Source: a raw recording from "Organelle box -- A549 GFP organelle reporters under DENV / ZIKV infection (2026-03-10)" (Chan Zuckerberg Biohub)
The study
Live A549 human lung adenocarcinoma cells, each well carrying one GFP-tagged marker (NPM1, H2BC21, ACTB, SLC3A2 or G3BP1), are imaged in 3D every 6 h in Dengue-infected, Zika-infected and two uninfected replicate wells.

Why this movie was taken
It is one of 15 Zika fields with the ACTB marker (well D3), collected for comparison with 16 Dengue fields (C3) and 31 uninfected fields (A3, B3); it was not chosen for what it shows and may be uneventful. Left panel: GFP-tagged ACTB, a marker for the actin cytoskeleton, as a spinning-disk maximum projection that may not span the whole cell depth (gamma 0.7; brightest parts can saturate). Right panel: the same field in label-free phase, one plane, reconstructed from brightfield. Scale 0.353 µm per pixel. There are four frames, at 0, 6, 12 and 18 h after the first; filming began a few hours after virus was added, with exact delay and dose not given. No channel reports which cells are infected. Cells can move, divide or detach unseen between frames. Bleaching, drift and focus are uncorrected. Fields of one well may overlap and are not independent replicates.

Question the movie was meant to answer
Do the GFP-ACTB signal, cell shape, cell number or phase appearance change over 18 h in the Zika well, and does any change differ from that in the uninfected and Dengue wells?

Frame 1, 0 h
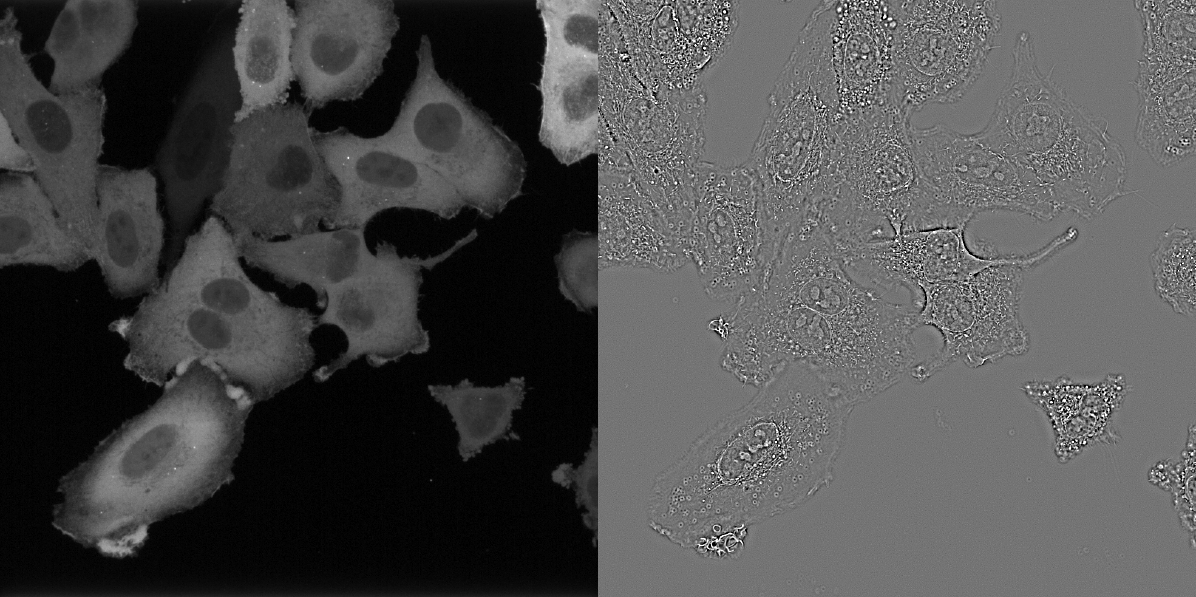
These A549 lung carcinoma cells hold their shape with a β-actin network that constantly exchanges subunits between a soluble pool and filaments. Polymerisation pushes out lamellipodia and ruffles at free edges, while actomyosin tension and adhesions to substrate and neighbours keep the cells spread. Zika virus enters by endocytosis and replicates on remodelled ER membranes. In other cells, infection has been reported to rearrange the cytoskeleton, form vacuoles and eventually kill, and the experiment asks whether any such change appears here over 18 h.

A few hours after virus addition, most cells are still well spread in a loose island, with intact nuclei and clear nucleoli in phase. GFP-ACTB fills the cytoplasm and is lower in nuclei, with few obvious stress fibres, so much of it is probably soluble or in fine meshwork. It concentrates in ruffles or folded protrusions at free margins and where the large elongated cell meets its neighbour, which appears binucleate. One cell extends a thin process, probably a retraction tail. Expression differs widely between cells, so brightness cannot mark infection. A small, granular, angular cell sits apart and may be stressed or poorly spread, but nothing ties it to Zika. This is the field's baseline.

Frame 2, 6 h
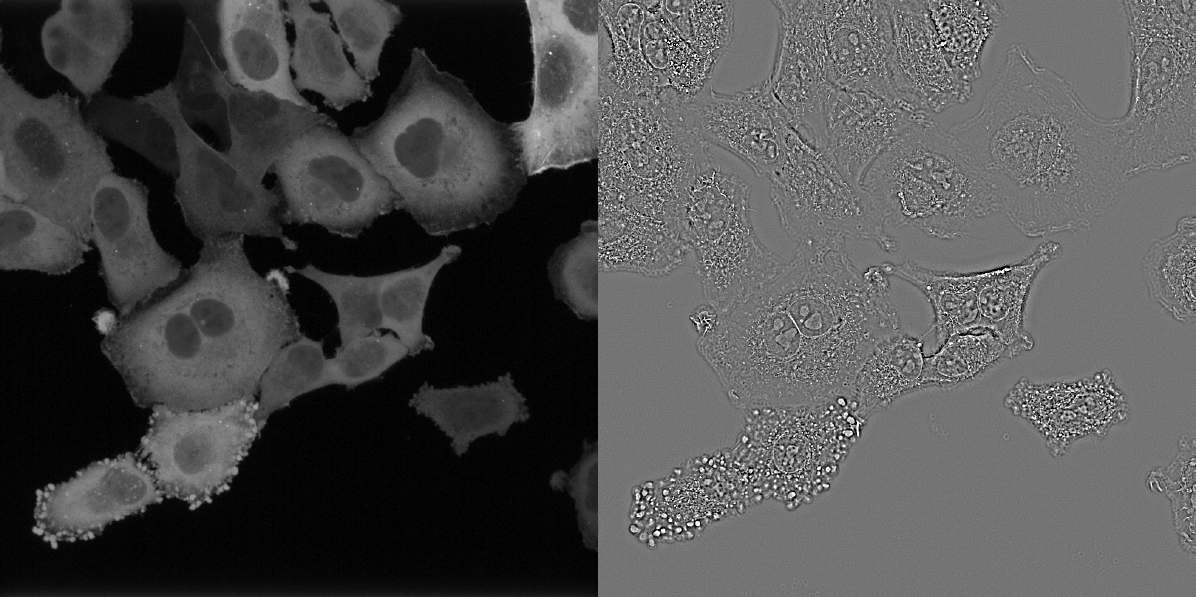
Several cells have probably divided, so the main activity in this interval is proliferation. The large elongated cell is replaced by two smaller ones with similarly high GFP-ACTB, one nucleus each and thin strands across the gap. In the group beyond the binucleate cell, two nuclei have become four, and at the top of the island one cell has given way to two separated by a narrow cleft. Mitosis itself fell between frames, so arrival of neighbours cannot be fully excluded.

The two strongly expressing cells are studded around their edges with small, actin-containing blebs. In other cells, blebs form when cortical contractility pushes cytoplasm against weakly anchored membrane, commonly as daughters exit mitosis and respread. Early apoptosis or virus-induced stress could also cause blebbing, but intact nuclei and continued attachment favour respreading for now. A cell near the top of the island that was blebbing at 0 h is now smooth, so blebbing here can reverse.

The binucleate cell stays spread and its paired nuclei have turned by about 30°, while compact actin-rich tufts mark its edges. The group beside it has pulled in most of the thin process and is now compact, with taut, concave margins suggesting actomyosin tension. The isolated granular cell remains attached and is longer, covering about 15% more area, which weakens the case that it was dying. Nothing here is specific to Zika.

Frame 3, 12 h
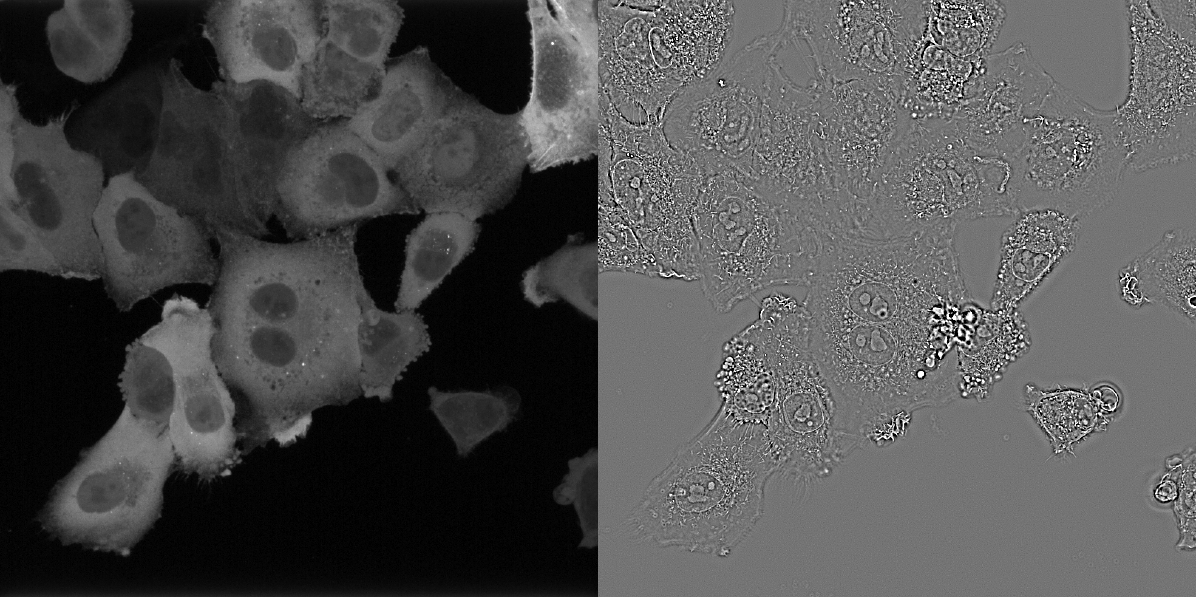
The two strongly expressing cells have lost most of their blebs and respread, supporting recovery after division over early apoptosis. One now lies along the binucleate cell with a GFP-ACTB-rich ruffle at one end and fine fibres at the other, suggesting front-rear polarity, with actin polymerising at the front and adhesions trailing behind. A dimmer cell with a scalloped edge sits against the pair; its origin was missed between frames.

In the island beyond the binucleate cell, two nuclei now lie where one large cell stood, by division or by arrival of a neighbour. One of these cells has lost the usual nuclear depletion: GFP-ACTB is about 1.3 times brighter over its nucleus than in the cytoplasm around it, against about half in the large cell at 6 h, and its cytoplasm is dimmer and mottled. Its nuclear barrier or actin transport may have changed, or its cytoplasm may have thinned; infection cannot be inferred.

The compact four-nucleus group has broken up, leaving a spindle-shaped cell and a small blebbing one. Phase-dense spheres beside the latter contain little GFP-ACTB and could be apoptotic fragments or blebs outside the projection; no death was captured. The isolated cell has shrunk by about a quarter, lost about a third of its summed GFP-ACTB and carries large blebs, renewing the possibility of stress.

The binucleate cell remains spread and ruffling, its nuclei now about 16 µm apart centre to centre. Small GFP-free spots in its cytoplasm are probably vesicles or lipid droplets; virus-related vacuoles cannot be distinguished here.

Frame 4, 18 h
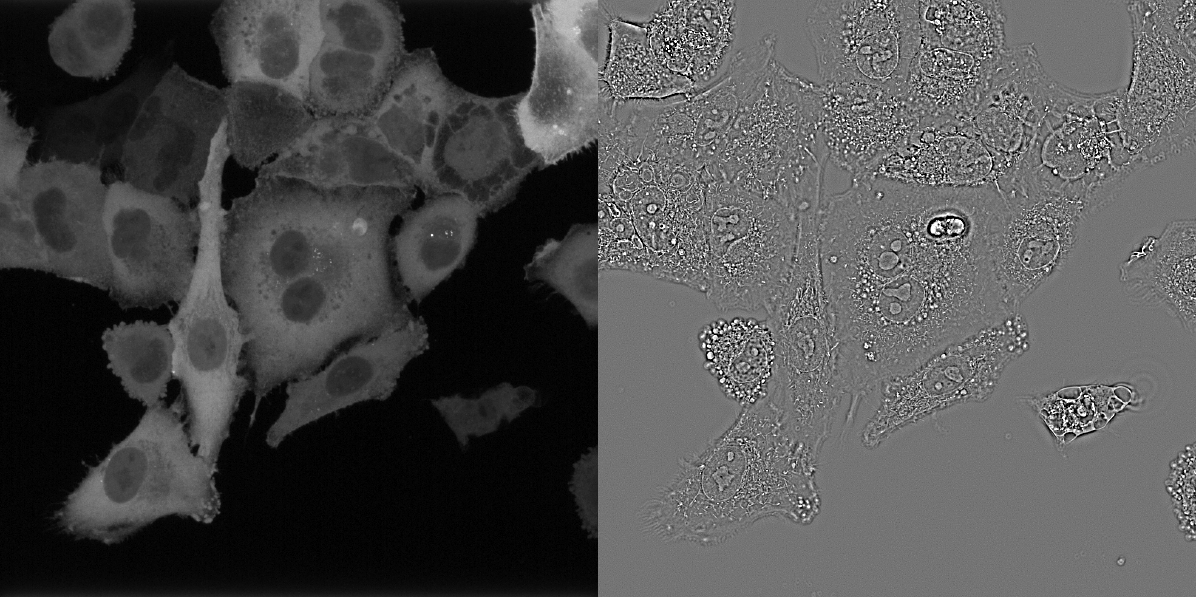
The strongly expressing cell has turned its polarity into a long protrusion: where its ruffle stood at 12 h, a tapered arm now reaches between the binucleate cell and its neighbours. Longitudinal GFP-ACTB texture beside the nucleus suggests aligned actin bundles carrying tension. The dim scalloped cell has rounded and blebs around its margin, probably from high cortical contractility and weak adhesion. The small blebbing cell has apparently respread as a spindle, with blebs at one end, so it was probably not dying.

The most notable change is in the island beyond the binucleate cell. The cell whose nucleus had filled with GFP-ACTB is now ringed by large GFP-free compartments, the widest about 10 µm, separated by thin actin-containing strands and matched by walls in phase; its nucleus is still brighter than its surroundings. The cell beside it has a few smaller compartments next to its nucleus, and a third has contracted, with bright actin ridges and crowded vesicles. The compartments are probably vacuoles. Zika causes ER-derived vacuolation in other cells [PMC6971992], but stress or macropinocytosis could also explain them. The isolated cell is smaller still, with large clear compartments in phase, strengthening the case for stress.

The binucleate cell remains spread; the refractile body over it carries a GFP-bright spot and could be cell debris, perhaps engulfed. Infection remains unproven, because no channel reports it.

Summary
These A549 cells keep remodelling a β-actin network. Polymerisation drives ruffles and protrusions, while myosin contraction and adhesion shape cell bodies and allow blebs when the cortex detaches from the membrane. At 0 h most cells were spread, with GFP-ACTB mainly diffuse in the cytoplasm, low in nuclei and enriched in edge ruffles. By 6 h several cells had probably divided, including one strongly expressing cell that left two blebbing cells; by 12 h both had largely lost their blebs and respread. One ruffled at one end at 12 h and had a long arm with aligned actin texture by 18 h. The four-nucleus group beyond the binucleate cell dispersed between 6 and 12 h, with debris-like spheres nearby. One island cell lost its nuclear depletion of GFP-ACTB by 12 h and was ringed by large GFP-free compartments, probably vacuoles, at 18 h; a neighbour had smaller ones, a third contracted, and the isolated cell shrank and vacuolated. The binucleate cell stayed spread throughout. Most cells thus kept a working cytoskeleton, while a few showed possible stress; infection status is unknown.

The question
This movie answers it partly. Cell shape changed from 0 to 18 h through probable division, respreading, migration and reversible blebbing, all of which also occur in uninfected cultures. GFP-ACTB moved locally into ruffles, blebs and protrusions, with no field-wide gain or loss: median signal within cells stayed within about 5% of its start, though bleaching is uncorrected. Nuclei rose from roughly 21 to 26 by 6 h and then held steady by eye; entry and exit prevent an exact balance. Phase appearance changed most at 18 h, when vacuole-like compartments matched GFP-free areas in two island cells. Similar large compartments were present at 18 h in both other Zika fields sampled and were not obvious in two uninfected fields; one Dengue field had mainly small, round, phase-dark inclusions instead. This fits Zika-associated vacuolation but does not prove it, because the sample is small, unblinded and has one Zika well. In another A549 study using Zika strain MR766, impedance began to fall about 24 h after infection as cells rounded [PMC9431523], so this movie may end near the onset of visible damage. Blinded scoring across all fields, compared by well and ideally in replicate experiments, is needed.

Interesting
First, the most vacuolated island cell had lost the usual nuclear depletion of GFP-ACTB by 12 h, before its large compartments appeared at 18 h: its nucleus was about 1.3 times brighter than nearby cytoplasm, against about half in the large cell standing there at 6 h. This could mean nuclear actin import, a damaged nuclear barrier or a recent division, and thin or displaced cytoplasm in the projection would exaggerate it. The change is clear, its cause is not; nuclear-to-cytoplasmic ratios in single z-planes and staining for Zika NS proteins and lamin would test it.

Second, the GFP-free compartments exclude actin and cluster around nuclei. I am fairly confident they are vacuole-like, but not of their origin. ER and LAMP1 markers, dextran uptake and viral antigen staining would separate ER swelling, endolysosomes and macropinosomes.

Third, the binucleate cell's nuclei turned and then moved apart, from about 13 µm between centres at 0 and 6 h to about 16 µm at 12 and 18 h, while it stayed spread without dividing. This binucleation predates the movie and may reflect failed cytokinesis or fusion, with motors moving the nuclei. The movement is clear, the cause unknown; faster imaging with DNA and microtubule labels, plus dynein inhibition, would help.

